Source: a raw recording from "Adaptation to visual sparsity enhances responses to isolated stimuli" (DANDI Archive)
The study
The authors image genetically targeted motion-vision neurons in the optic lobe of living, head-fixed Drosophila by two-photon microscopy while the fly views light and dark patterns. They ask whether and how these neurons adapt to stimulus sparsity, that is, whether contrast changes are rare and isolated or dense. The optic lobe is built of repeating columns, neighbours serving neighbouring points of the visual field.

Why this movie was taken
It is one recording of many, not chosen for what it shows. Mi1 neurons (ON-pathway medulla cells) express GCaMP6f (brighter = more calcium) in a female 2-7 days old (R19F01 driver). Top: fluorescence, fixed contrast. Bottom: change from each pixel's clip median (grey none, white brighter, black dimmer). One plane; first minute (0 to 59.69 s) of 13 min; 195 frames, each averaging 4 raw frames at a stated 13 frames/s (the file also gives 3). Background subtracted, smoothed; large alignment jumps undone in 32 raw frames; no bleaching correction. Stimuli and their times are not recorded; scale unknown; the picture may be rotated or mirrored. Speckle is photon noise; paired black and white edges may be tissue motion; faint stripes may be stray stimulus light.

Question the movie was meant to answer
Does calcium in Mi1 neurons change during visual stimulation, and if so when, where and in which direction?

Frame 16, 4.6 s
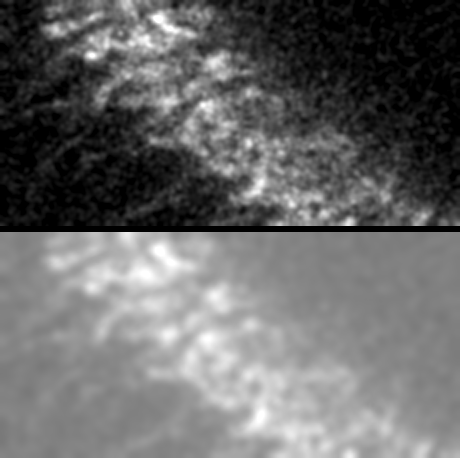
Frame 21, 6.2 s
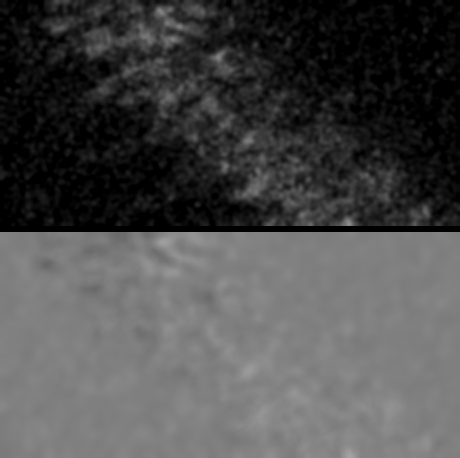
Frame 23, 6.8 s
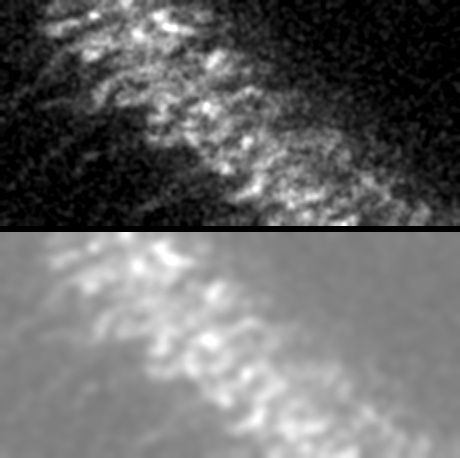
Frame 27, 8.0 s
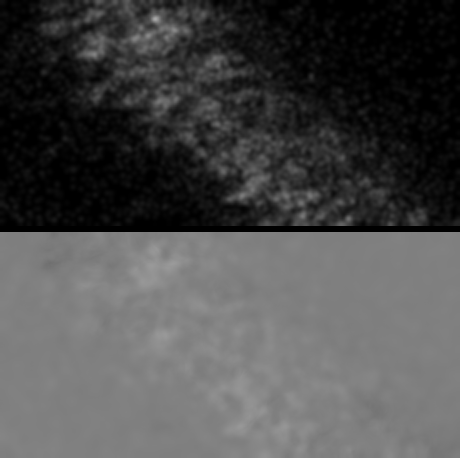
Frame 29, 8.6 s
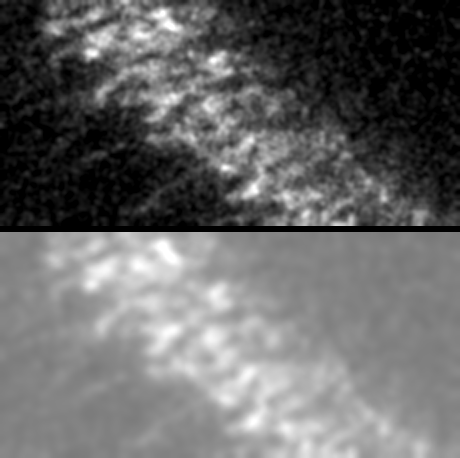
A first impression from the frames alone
Photon speckle in tissue without arbors may follow the beat and switch slightly before Mi1, acting as a hidden stimulus record. Seen: the empty tissue looks grainier at 4.6, 4.9, 6.8, 8.6, 10.8, 15.1 and 16.9 s, and clearly quieter at 8.0, 11.7, 12.0 and 13.5 s. The match to arbor brightness is imperfect. At 10.2 s (and less clearly 6.2 s) the empty tissue is grainy while the arbors are near the median, just before a rise. At 13.5 s it is quiet while the arbors are still strongly bright, during a fall. During the later long responses (46.2, 54.2 s) it stays comparatively dark although the arbors are just as bright. Knowledge: stray display light adds photon noise everywhere, and subtracting a mean background removes the offset but leaves the extra variance. Inference: the speckle may report full-field light switching on just before Mi1 gains calcium and off just as it starts to lose it. That would give direct evidence for ON polarity inside this file. Weaker speckle in the long responses would suggest a stimulus with less total light, such as a pattern. This is judged by eye and is not measured.

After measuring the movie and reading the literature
Background speckle secretly records the fly's light flashes
Grain in empty parts of the image switches on and off in seven one-second pulses and most likely comes from display light leaking into the microscope, so it shows that Mi1 cells brighten just after light-on, while in one other fly the OFF-type Tm2 cells brighten around light-off.

What could not be tested comes first. The stimulus log, the raw unsubtracted frames and the source paper were not available. That the light is the display's, and full-field, is inference. In the late responses the speckle does not lead Mi1, and a model from the train fails there (R2 0.25).

What is seen: in tissue without Mi1 arbors, speckle during the seven-beat train is not a dim copy of calcium. It is nearly a square wave, about 1 s on and 1 s off, period 2.02 s. All 19 frames checked by name behave as the first reader said. Mi1 half-rise follows speckle-on by 0.21 s and half-fall follows speckle-off by 0.35 s; the sign holds in 7 of 7 cycles with either panel and three thresholds. At equal arbor brightness, speckle is stronger while Mi1 rises than while it falls in 3 of 3 bins. Fitted on the first pulses, a leaky integrator of speckle predicts the later ones with R2 0.86. In 5 of 7 onsets the empty tissue brightens partway down the scan, as light switching on mid-frame would do.

The strongest test of scattered GCaMP light is another fly with Tm2 OFF cells. The same train appears in empty tissue there, in antiphase to the cells (r -0.73). This is one fly, and relies on the clipped top panel; the linear panel is too coarse (r -0.54). Whether Tm2 rises just before or after speckle-off depends on the threshold. A second Mi1 fly repeats the ON relation in 6 of 7 pulses, again only in the top panel. Three other movies do not test the train.

Processing could not have produced the main result: averaging four frames treats both signals alike, and the unclipped linear panel agrees with the clipped one. But lags of one frame are near the sampling limit and include indicator kinetics.

The reading is therefore supported for the train: light comes on, Mi1 gains calcium; light goes off, it starts to lose it. That is textbook ON polarity; PMC13211874 shows Mi1 flash responses with the same indicator. Stimulus crosstalk in two-photon imaging is also well known (PMC9041195). The late responses have peak excess speckle 23-30% of the flash level in 4 of 4 cases, which suggests less total light, but this extrapolates a fit and fluorescence contributes.

What is left as new is a use: timing unrecorded flashes from leftover noise. It is a practical gain rather than a biological one.

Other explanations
Scattered or out-of-focus GCaMP light as main source in the train: predicts variance scaling with arbors at zero lag. Against it: hysteresis 3 of 3 bins, lead 7 of 7, Tm2 antiphase. Under 5%. It does contribute: far rows nearest the band are brightest and noisiest in late responses.

The same for the late responses: about 35%. For: best lag near zero in 3 of 4, zero-lag r2 0.65. Against: speckle remains raised near 41 s and 48-49 s while arbors fall, and the excess over the train-decay fit.

Processing: top-panel pixels are clipped at zero (31% of far pixels here, 49-52% in 696 and 829), so there speckle and local mean are not independent (r 0.95-0.98). In the main movie the unclipped linear panel gives the same lags, so clipping did not make the train. Four-frame averaging blurs both signals identically and cannot create a lead. Background subtraction removes one number per frame and does not change variance except through row steps. About 2%.

Tissue motion: predicts repeatable structure; speckle is nearly uncorrelated between frames in the train. No separate motion trace was measured. About 1%.

Laser or detector gain cycling with the stimulus: should scale GCaMP at zero lag and not oppose Tm2. About 2%; not directly tested.

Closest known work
Nearest for the biology: PMC13211874 (opened, passages). Mi1 GCaMP6f under full-field flashes: transient rise at light onset, then a plateau. Same cell, indicator and ON polarity; differs in that flashes were delivered knowingly, not inferred from noise.

Nearest for the artefact: PMC9041195 (opened, passages). Stimulus light causes light artefacts in two-photon images; cured by line-synchronised LEDs. Same leak, treated as a nuisance.

PMC6783264 (opened, passages): stimulus light must be kept from the photomultipliers by spectral or temporal separation. No noise readout.

PMC7515906 (opened, passages): Drosophila two-photon set-up with filters against stimulus bleed-through. No recovery of timing.

PMC8371135 (opened, passages): ON/OFF full-field flashes on Tm9 and Tm4, both OFF-preferring. Different cells.

Left as new: only the use of residual noise variance to recover unrecorded flash times in a deposited file.

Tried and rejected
Linear-panel speckle in 696 and 829: grey step (60, 31 raw units) too coarse; 696 gives no usable crossings, lag curve or hysteresis. First 696 pulse: wrongly paired (2.3 s) because no arbor rise was detected in the searched window; its mean lags (0.49, 0.66 s) are discarded, the other six are 0.09-0.30 s (on) and 0.24-0.51 s (off) at half height. Left-flank speckle: contaminated by Mi1 processes. Best-step R2: quiet frames also reach 0.52 (median), so step size was used. Two of seven onsets have no clear step. Millisecond timing from row steps: four raw frames are averaged, so the raw frame is ambiguous. Train model for late responses: fails (R2 0.25). Mean far brightness: background-subtracted and clipped, so variance was used.

